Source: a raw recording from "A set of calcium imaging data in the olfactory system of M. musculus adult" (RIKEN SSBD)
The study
In vivo two-photon GCaMP imaging of the adult mouse olfactory system, from sensory neurons to mitral/tufted cells, comparing activity during nasal airflow (natural breathing, artificial sniffing or continuous flow) and during odors at several dilutions.

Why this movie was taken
It is one of a series giving benzaldehyde or valeraldehyde (1:100) under periodic or continuous airflow. Here the labels indicate benzaldehyde with periodic airflow, one artificial sniff per 0.6 s. The target is mitral/tufted cells, inferred to be their dendrites in glomeruli; the GCaMP variant is not recorded. Both panels show the same 509 x 24 µm strip. Top, gray: fluorescence, lightly smoothed. Bottom: dF/F against the mean of 47-52 s, blurred by 4 µm; black no change, red +30%, yellow +80%, white +150% or more, blue -25%, cyan -50%. There are 207 frames, 0.106 s apart, each the mean of 3 scans, covering 47.0-68.8 s of a 76 s recording. Stimulus times are not recorded; odor onset at about 54 s is inferred from other trials. Motion and bleaching are uncorrected, and single frames can be noisy.

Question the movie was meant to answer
Does fluorescence along the strip change around the odor period or with the sniff cycle, and if so where, when and in which direction?

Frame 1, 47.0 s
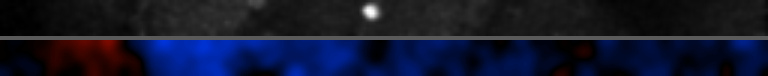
Mitral and tufted cells, the output neurons of the olfactory bulb, are being watched before the inferred odor onset, when any drive should come from airflow and the bulb's own activity. Each sends an apical dendrite into usually one glomerulus, where axons of sensory neurons sharing one odorant receptor release glutamate; depolarization then admits calcium, which GCaMP reports. Periglomerular and other interneurons inhibit both the sensory terminals and the dendrites, so calcium may fall as well as rise. Sensory neurons can also respond to airflow pressure, so the 0.6 s sniffs may pace the dendrites without odor. The experiment asks how benzaldehyde alters that activity.

The neuropil is already uneven: calcium in most of the strip sits below its 47-52 s mean, most strongly in a broad, faintly brighter patch that is probably one glomerulus, while the neighboring territory near one end is modestly above. Adjacent glomeruli may therefore be at different phases of the sniff cycle or under different inhibition, though noise or slight motion could contribute to this single frame. The compact, very bright body stays near its mean; it may be a heavily labeled cell or process, or autofluorescent material, and its brightness alone does not indicate activity.

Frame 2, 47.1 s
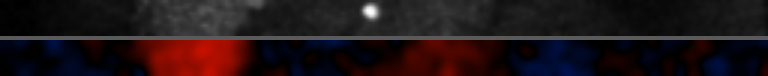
The mitral and tufted dendrites in the broad patch have been excited together. Within about 0.1 s their GCaMP signal goes from about 15% below its mean to about 20% above it, while the neuropil beside them only returns to about its mean. This sharp border supports the earlier reading of a single glomerulus, where cells share sensory input and are coupled by gap junctions and dendritic glutamate.

A second territory, just past the compact bright body, rises more weakly, to about +8%, while the end region that had been above its mean falls back. The bright body keeps its position, which argues against a sideways shift, though movement in depth remains possible.

With odor not expected for several seconds, the likely drive is a sniff: air pressure or residual odor exciting some receptor types more than others, or central rhythm. Repetition every 0.6 s would support sniff locking; one rise cannot.

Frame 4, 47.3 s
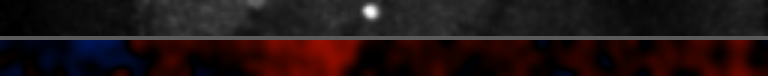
The broad glomerulus has finished its burst, and the one beside it takes over. Its mitral/tufted dendrites hold about 20% above their mean for about another 0.1 s, then lose nearly all of that by 47.3 s. Meanwhile the neuropil between it and the bright body climbs from near its mean to about +13%. Calcium also rises weakly toward the far end, while the second territory beyond the bright body fades.

This stagger of about 0.1 s suggests that neighboring glomeruli have different phases within one sniff cycle. In other bulb recordings, tufted and mitral cells lock to different parts of the sniff (PMC7378796), and receptor sensitivity probably adds to the spread. Separate sensory inputs probably explain the stagger better than excitation spreading sideways, but one sequence cannot distinguish them.

Falling drive, perhaps helped by periglomerular inhibition, could end the first burst. The drop is fast for many GCaMPs, so movement in depth may exaggerate it, although the rising neighbor argues against a uniform artifact.

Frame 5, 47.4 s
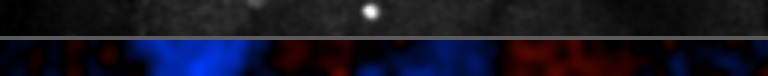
The mitral and tufted dendrites of the broad glomerulus have dropped into the trough after their burst, with calcium passing from about its mean to some 18% below it, close to the level at 47.0 s. Because the reference mean includes the bursts themselves, this low level may simply be the resting state between sniffs, as calcium is pumped out and sensory drive lapses; periglomerular inhibition could deepen it, but need not.

The next glomerulus follows later, losing most of its +13% while staying slightly above its mean. Just beyond the bright body, the second territory falls modestly below its mean, while the one past it rises weakly. These opposing changes favor different phases in separate glomeruli over whole-field movement, although the weaker changes are near single-frame noise.

If sniffs pace the broad glomerulus, its next rise should come near 47.7 s.

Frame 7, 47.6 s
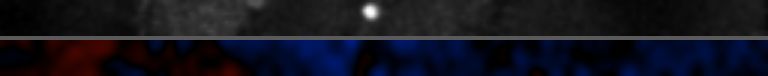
The mitral and tufted dendrites of the broad glomerulus are being excited again. Their calcium first sinks further, to roughly 27% below its mean at 47.5 s, so the trough had not bottomed out at 47.4 s as I implied; it then returns to about the mean within one frame. The start comes about 0.5-0.6 s after the first rise, close to the predicted sniff period given 0.1 s sampling. Sniff pacing is now more likely, though two cycles could also reflect breathing-related movement or a central rhythm.

The order also repeats. The territory at the near end rises by 47.5 s, to about +8%, while the broad glomerulus is at its minimum, just as it was already raised at 47.0 s before the first burst. The two run nearly in opposite phase, so the near end's sensory input could either lead the broad glomerulus within a sniff or trail it from the previous one.

The glomerulus that fired late last cycle has now fallen modestly below its mean, and the weak rise beyond the bright body has faded. The second territory dips at 47.5 s and partly recovers.

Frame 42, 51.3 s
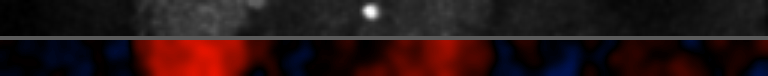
The mitral and tufted dendrites of the broad glomerulus are still driven once per sniff, and their calcium has kept its rhythm since 47.6 s. It rises to about +20% at 50.7 s, sinks to about 26% below its mean by 51.1 s and is some 23% above it again at 51.3 s. The latest upward crossing comes 3.6 s after the one at 47.6 s, which fits six 0.6 s sniffs and strengthens airflow pacing over an independent rhythm. Fluorescence rises by about two thirds from trough to peak, so the apparent dips probably mark lapses in drive rather than strong inhibition.

The phase order has held too. The near end rises during the broad glomerulus's trough, while the adjacent glomerulus lags it by about 0.1 s. The second territory swings about half as far, from roughly -14% to +13%, nearly in step with the broad one. Such fixed, differing phases suggest separate sensory inputs, although airflow-linked movement could still contribute. This is the pre-odor baseline.

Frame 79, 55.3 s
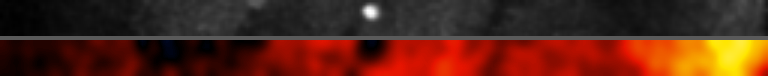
Benzaldehyde has now probably reached the nose, and mitral/tufted dendrites along nearly the whole strip are excited, well beyond the airflow rhythm. At 54.6 s they still sat in the familiar trough. By 54.7 s the broad glomerulus had reached about +50% and the second territory +80%; at 54.8 s the adjacent glomerulus topped +115% and the one past the second territory neared +100%. The far end, which had swung by only about 7% either way with airflow, rose last, reaching about +140% overall at 55.0 s, with its hottest part above +150%.

The broad glomerulus, the strongest follower of airflow, peaked at only about +60% and was already falling at 54.9 s, so airflow and odor sensitivity differ. Staggered onsets probably reflect receptor affinity and mitral/tufted timing. By 55.3 s, one sniff later, calcium has fallen, but only to about the mean in the broad glomerulus and +75% at the far end, suggesting continued firing or slow clearance.

The near end peaks near +45% at 55.0 s, about 0.2 s after the broad glomerulus, so their opposite airflow phases may reflect a long lag rather than a lead.

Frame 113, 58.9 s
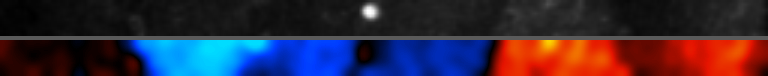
Benzaldehyde's initial broad excitation has split into opposite, glomerulus-specific states. The mitral/tufted dendrites of the broad glomerulus, the strongest airflow followers, gave no second odor burst: calcium was already 25% below its mean at 55.7 s and now stays about 40-44% below it throughout a full sniff, well under the pre-odor trough of about -27%. Its neighbor took longer, firing to about +107% and then +76% on the next two sniffs before fading over about 3 s to weak swings near -20%. Airflow still paces the bulb, because the second territory swings from about -16% to +40% and the one past it from roughly +25% to +120%, peaking about 0.1 s later.

The broad glomerulus is therefore suppressed, not merely less odor-sensitive. Inhibition of its dendrites or sensory terminals by periglomerular or short-axon cells is possible, as are receptor antagonism, adaptation or block of its sensory firing. In other mouse recordings, suppressed mitral/tufted calcium nearly always came with reduced glutamate input (PMC8059884), which favors lost sensory drive. Postsynaptic calcium alone cannot separate these.

The far end has declined to about +8 to +50%, consistent with adaptation, while the near end pulses up to +35%, more than before odor. Sharp borders between opposite changes argue against focus drift.

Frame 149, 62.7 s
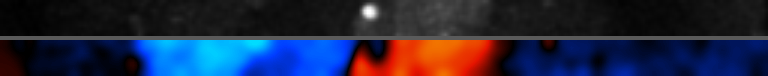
Activity has shifted between glomeruli: the second territory's mitral/tufted dendrites now dominate, while the two territories beyond them have fallen quiet. The change was abrupt. After the last strong bursts at 60.2-60.6 s, calcium along the whole strip sank together, and by 61.0 s every glomerulus lay below its mean, the second territory near -25%. The second territory then fired at 61.2 s, 1.0 s after its previous rise rather than 0.6 s, so either a sniff was skipped or delayed, or its dendrites now fire at another point in the cycle. Each burst since climbs from just below its mean to about +80-120% within roughly 0.2 s. Its peaks were near +40% at 58.9 s and only about +12% before odor. The one past it now barely reaches its mean, after sinking to about -17%, and the far end stays slightly below its own.

Benzaldehyde has probably been withdrawn, though no stimulus time confirms this. Loss of odor drive would quiet those two, while release from inhibition or a rebound could amplify the second territory's airflow response; lingering odor is an alternative.

The broad glomerulus remains about 36-45% below its mean and its neighbor near -27%, with only faint pulses. Because their suppression outlasts the odor-driven activity at the far end, inhibition from there looks less sufficient; sensory adaptation, slow presynaptic inhibition or inhibition from the second territory remain possible.

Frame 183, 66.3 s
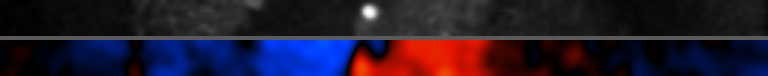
The broad glomerulus has largely escaped its suppression: its mitral/tufted dendrites again follow each sniff, rising from about -35% at 65.8 s to about +15% by 66.2 s, nearly their pre-odor swing. The bursts returned step by step, their peaks climbing from about -31% at 63.1 s to -20% at 64.4 s and above the mean from 65.5 s. The floor, up from about -45%, has recovered less than the peaks, so what was missing was mainly excitatory bursts. That argues against bleaching or focus drift as the cause of the earlier silence.

Recovery over seconds fits sensory neurons regaining sensitivity as benzaldehyde clears, or slow presynaptic inhibition wearing off. The second territory still peaks near +85-95%, down from about +120% but far above baseline, so inhibition from it alone, which I left open at 62.7 s, now looks less likely. The broad glomerulus trails it by a frame or less, though they were in step before odor, perhaps reflecting incomplete recovery. The near end, which used to peak in the broad glomerulus's trough, now rises weakly with the second territory.

The late-firing neighbor pulses weakly between about -25% and -15%, so recovery is glomerulus-specific. The territory past the second one again pulses, to about +35%, while the far end stays quiet.

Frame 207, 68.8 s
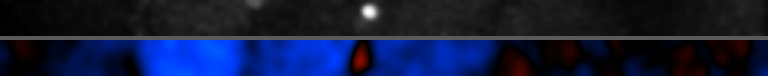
Airflow again drives most of the strip, but the mitral/tufted dendrites have not simply returned to their pre-odor pattern. Within one sniff the broad glomerulus rises from about -32% at 68.3 s to +30% at 68.5 s, then falls to about -26% by 68.8 s, so its bursts are restored in size. The second territory's peak has eased to about +42%, still over three times its pre-odor size but falling sniff by sniff, as expected if lingering odor or rebound excitation is fading.

Timing remains altered. The broad glomerulus still trails the second territory slightly, and the one past that now begins first, whereas at 58.9 s it peaked later. The formerly late-firing neighbor regains a weak swing, from about -21% to near its mean at 68.4-68.5 s, no longer following the broad glomerulus, and the near end stays in step with them instead of in opposite phase. Original late inputs may still be suppressed, leaving earlier drive, or scattered light from active neighbors may contribute. Lasting adaptation or inhibition could reset these phases; the movie ends before full recovery.

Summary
Mitral and tufted cells receive sensory glutamate in glomeruli, where local interneurons inhibit both their dendrites and the sensory terminals; GCaMP reports the resulting calcium. Before odor (47.0-54.6 s), airflow drives these inferred glomeruli unequally. The broad glomerulus swings from about -27% to +22% every 0.6 s, the second territory about half as far and in step, the neighbor lags by 0.1 s, the near end runs almost in opposite phase, and the territory past the second hardly follows.

At 54.7-55.0 s, probably as benzaldehyde arrives, calcium rises along nearly the whole strip, latest at the far end (about +140%). The broad glomerulus gives one burst and is below its mean by 55.5 s; its neighbor fires for several sniffs before it too sinks. By 58.9 s both are low, while the second territory and the one past it still pulse. At about 61.0 s the whole strip dips together. The territory past the second then stays quiet, down to about -17%, until about 62.3 s, while the second peaks near +120% at 62.5-63.1 s. By 66.3-68.8 s the broad glomerulus has regained its bursts, but the pattern across glomeruli has not recovered.

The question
Yes: calcium changes with both airflow and the inferred odor period. The sniff rhythm is clear in the broad glomerulus (trough 47.5 s, peak 51.3 s), and the second territory pulses throughout except for a gap at 60.8-61.1 s. Around odor, calcium rises almost everywhere from 54.7 s, then diverges: the territory past the second stays sniff-locked with peaks above +100% until about 60.6 s, while the broad glomerulus and its neighbor are suppressed at 58.9 and 62.7 s. Where, when and direction are answered clearly. A second benzaldehyde trial under periodic airflow repeats the sequence almost exactly, and a continuous-airflow trial lacks the pre-odor rhythm, so airflow pacing and a stimulus-locked odor response are well supported. Odor timing is still inferred, and no blank was examined. Uncorrected movement cannot easily explain opposite, sharply bordered changes that repeat between trials.

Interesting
1. The strongest airflow follower loses its bursts during odor and is still nearly silent at 62.7 s, after the far end has quieted. In a valeraldehyde trial the far end and second territory are driven as hard, yet this glomerulus keeps a reduced rhythm, so lateral inhibition from them alone is unlikely. Sensory adaptation or block, receptor antagonism or slow presynaptic inhibition remain. The silence is certain; its cause is open. Image sensory terminals in the same glomerulus, with and without a GABA-B blocker.

2. Odor leaves two glomeruli with larger airflow responses: the second territory jumps from about +12% peaks before odor to +120% afterward, and the one past it from almost nothing to about +35% from 64 s. The repeat shows the same; the continuous-airflow benzaldehyde trial shows no such bursts in the second territory, so they depend on pulsed airflow. Lasting gain and residual odor carried by each sniff are both possible. Measure odor with a photoionization detector and compare blank trials and longer recordings.

3. Sniff phase differs between glomeruli and shifts after odor: the near end moves from nearly opposite phase to in step with the second territory, and the broad glomerulus, once in step, trails it by about 0.05 s. Both shifts recur in the repeat; the second is below one frame, so confidence in it is moderate. The cycle also restarts after a 1.0 s gap at 60.2-61.2 s, and whether a sniff was delayed is unknown. Record the airflow and image faster at varied sniff rates.

